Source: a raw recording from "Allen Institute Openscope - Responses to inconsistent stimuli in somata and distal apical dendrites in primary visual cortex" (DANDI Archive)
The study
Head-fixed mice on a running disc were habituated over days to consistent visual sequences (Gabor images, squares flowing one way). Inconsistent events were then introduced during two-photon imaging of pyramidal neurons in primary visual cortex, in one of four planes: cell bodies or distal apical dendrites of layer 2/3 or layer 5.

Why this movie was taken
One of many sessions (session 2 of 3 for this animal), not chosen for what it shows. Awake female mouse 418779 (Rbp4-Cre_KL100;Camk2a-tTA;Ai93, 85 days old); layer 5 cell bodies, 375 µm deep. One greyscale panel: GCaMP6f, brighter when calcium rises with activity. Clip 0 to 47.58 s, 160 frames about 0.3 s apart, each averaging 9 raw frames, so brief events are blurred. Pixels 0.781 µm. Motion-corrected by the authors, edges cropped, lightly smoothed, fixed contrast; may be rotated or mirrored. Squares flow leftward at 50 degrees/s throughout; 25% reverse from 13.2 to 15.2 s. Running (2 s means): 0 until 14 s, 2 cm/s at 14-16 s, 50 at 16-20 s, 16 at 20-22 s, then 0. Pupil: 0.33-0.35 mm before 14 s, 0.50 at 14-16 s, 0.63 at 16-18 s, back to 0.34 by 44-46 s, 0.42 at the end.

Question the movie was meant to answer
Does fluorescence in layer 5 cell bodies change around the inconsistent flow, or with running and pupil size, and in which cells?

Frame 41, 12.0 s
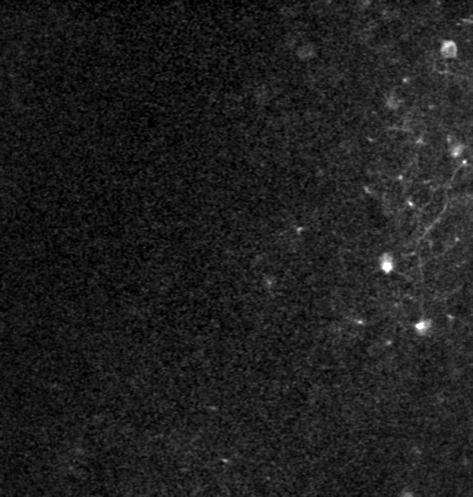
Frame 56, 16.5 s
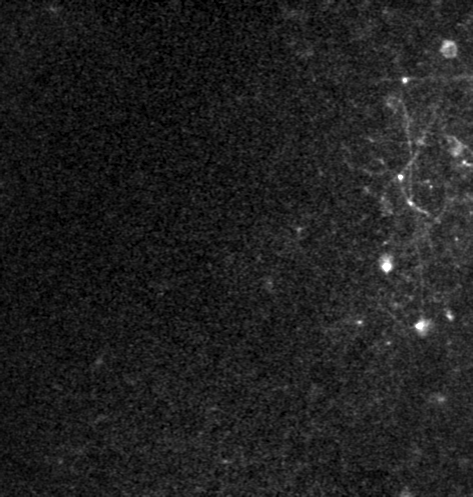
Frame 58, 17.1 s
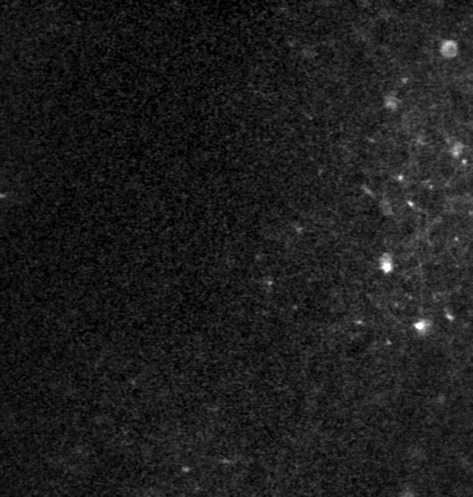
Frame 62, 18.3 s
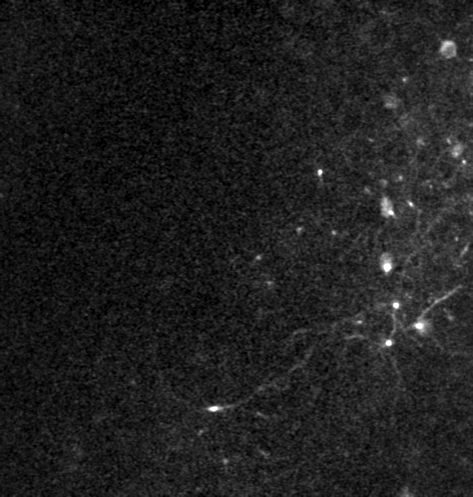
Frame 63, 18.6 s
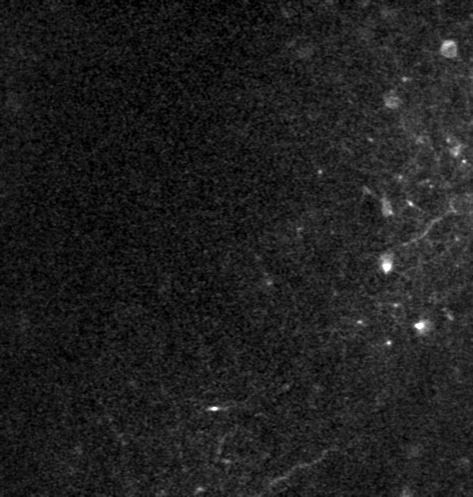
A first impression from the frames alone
Two separate dendritic arbors may fire in a repeated order, A then B, within about 0.6 s. The notes list the two sets separately, but their times pair up. A flares at 10.8, 22.7 and 32.0 s, and B peaks at 11.1, 23.0 and 32.6 s; both are lit at 24.2 s. So four of the six clear B events (11.1, 23.0, 24.2, 32.6, 36.2, 47.0 s) come with or just after A, and none of them is followed shortly by A alone. The pairing occurs both before the reversal and at rest after the run, so neither flow reversal nor running is needed. It could be a small recurrent motif, a shared slow input reaching one cell earlier, or spontaneous up-state-like drive. A also fires without strong B (16.5, 25.7 s), and B follows a third trunk at 35.6-36.2 s, so the link is loose. I found the pairing after looking at many structures, and averaging over 0.3 s limits the ordering.

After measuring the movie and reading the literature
Two dendrite trees may flash together, order unfixed
In one 48-second movie of mouse visual cortex, two sets of nerve-cell branches brightened within about 0.6 s of each other on 5 of 7 occasions when the first lit up, but neither reliably came first, and movies from the days before and after do not firmly confirm the link.

The tests that would settle this cannot be run here: cross-correlation of the unaveraged recording over whole sessions, with running and pupil regressed out. The independent test that could be run, the same two structures on the previous day, is inconclusive.

Pyramidal neurons filled with a calcium indicator light up along their branches when active. The first reader saw two branch sets, A and B, flashing in a repeated order. Both are real units: parts of A rise together (r 0.7-0.8), as do parts of B (0.76-0.81). Image motion is at most 0.4 pixel, and spot and trunk are about 190 um apart. Each often flashes alone, so they are probably different neurons (inference).

In this movie 5 of 7 A events have B within two frames, against 1.5 expected (p 0.003, uncorrected for choosing this pair). Most pairings occur with only one or two other spots active. On the previous day, 3 of 5 A events share B's frame, which alone is not significant (p 0.14; 0.14-0.30 across thresholds; threshold-free 0.06). Two of that session's busiest moments are population bursts; without them the correlation is 0.18 (p 0.054). On the following day, with running and Gabor images, A has no clear event while B fires five times, and there is no link (p 0.5). Pooled over this movie and the previous day, 8 of 12 gives p 0.001, but that includes the movie in which the pair was picked.

The order is not established. Here, by onset, 3 pairings have A first, 1 is in the same frame and 1 has B first; the lag asymmetry has p 0.056. At 24.2 s B peaks before A, and near 47 s B starts first. The previous day has 3 of 3 in the same frame. The reader also missed a B event at 4.8 s.

Nor is the pair exceptional: of 889 distant spot pairs, 32 are at least as correlated in both sessions, 7.5 expected if independent, although several spots belong to one cell.

Averaging nine raw frames could not create flashes in separate arbors, but it hides any lead under 0.3 s and can turn a small delay into a whole frame or none. Choosing one 48 s excerpt and one pair could have produced the apparent motif.

I favour shared input or a loosely co-active group (50%), with chance in a selected pair next (35%); cause is untested. The dataset paper plots pairwise correlations (Fig. 7c caption) without, in passages read, event order. Co-active groups and sequences persisting over days are known in layer 2/3 (PMC8376248). What is left as new is at most one example pair in a layer 5 line.

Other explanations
1. Chance coincidence in a pair picked from many: about 35%. For: post hoc choice, session 1 alone p 0.14-0.30, 32 pairs as good or better in both sessions. Against: session 1 leans the same way (3 of 5, 1.55 expected).
2. Field-wide population bursts as sole cause: about 8%. For: session 1 frames 17-18 and 128 have 10-17 other spots active, and dropping them weakens the link to p 0.054. Against: the main-movie pairings and session 1 frames 106 and 142 have only 1-2 of 77 or 117 other spots active.
3. Directed A-to-B motif: about 5%. For: 3 of 5 main-movie pairings at +1, +1, +2 frames, asymmetry p 0.056. Against: B peaks first at 82-83 and starts first at 157-159; session 1 has 3 of 3 in the same frame and asymmetry of the opposite sign (-0.19, p 0.81). A lead under 0.3 s cannot be excluded.
4. One neuron with branch failures: about 1%. Each arbor often fires alone at full size: A at 56, 87 and in session 1 at 68, 95.
5. Motion, focus or bleed-through: about 1% (190 um spacing; arbor-shaped flares).

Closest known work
PMC8376248 (opened in passages), nearest: awake mouse V1, two-photon; pairs tested by circular-shift surrogates; co-firing groups persist across days, and a supplementary seqNMF analysis in about 1 s windows reports persistent sequences. Same: co-active pyramidal cells. Differs: layer 2/3 and many cells. Left as new: at most one example pair of arbors in a layer 5 mouse line, without a sequence and not firmly replicated.
PMC6974354 (opened in passages): branches of one V1 layer 5 neuron share nearly all apical-tuft transients (r about 0.92; branch-specific under 3%). Same: whole-arbor flashes. Differs: within one cell.
PMC6658836 (search opening only): absence of repetitive correlation patterns between adjacent neurons in anaesthetised rat S1. A caution.
PMC10192216 (opened in passages): the dataset's own pairwise-correlation check.

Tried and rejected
Fixed A-then-B order: not supported. Motion and repeated frames: none. Global burst as sole cause: disfavoured but it contributes in session 1. My first pooled statistics used hand-listed events mixing onsets and peaks, notably session 1 frame 142-143; replaced by automatic onsets at three thresholds. A check's onset of -3 frames at 82 is a window error that catches B's event at 79. Session 3: B is detected at 9-18 SD and A's spot is visible but steady; a weak A signal at frames 17-19 passes only the lowest threshold, with no B within 2 frames. A small focal shift could hide A's neurite. Not run, because not available: the unaveraged recording, full sessions, running and pupil regression.

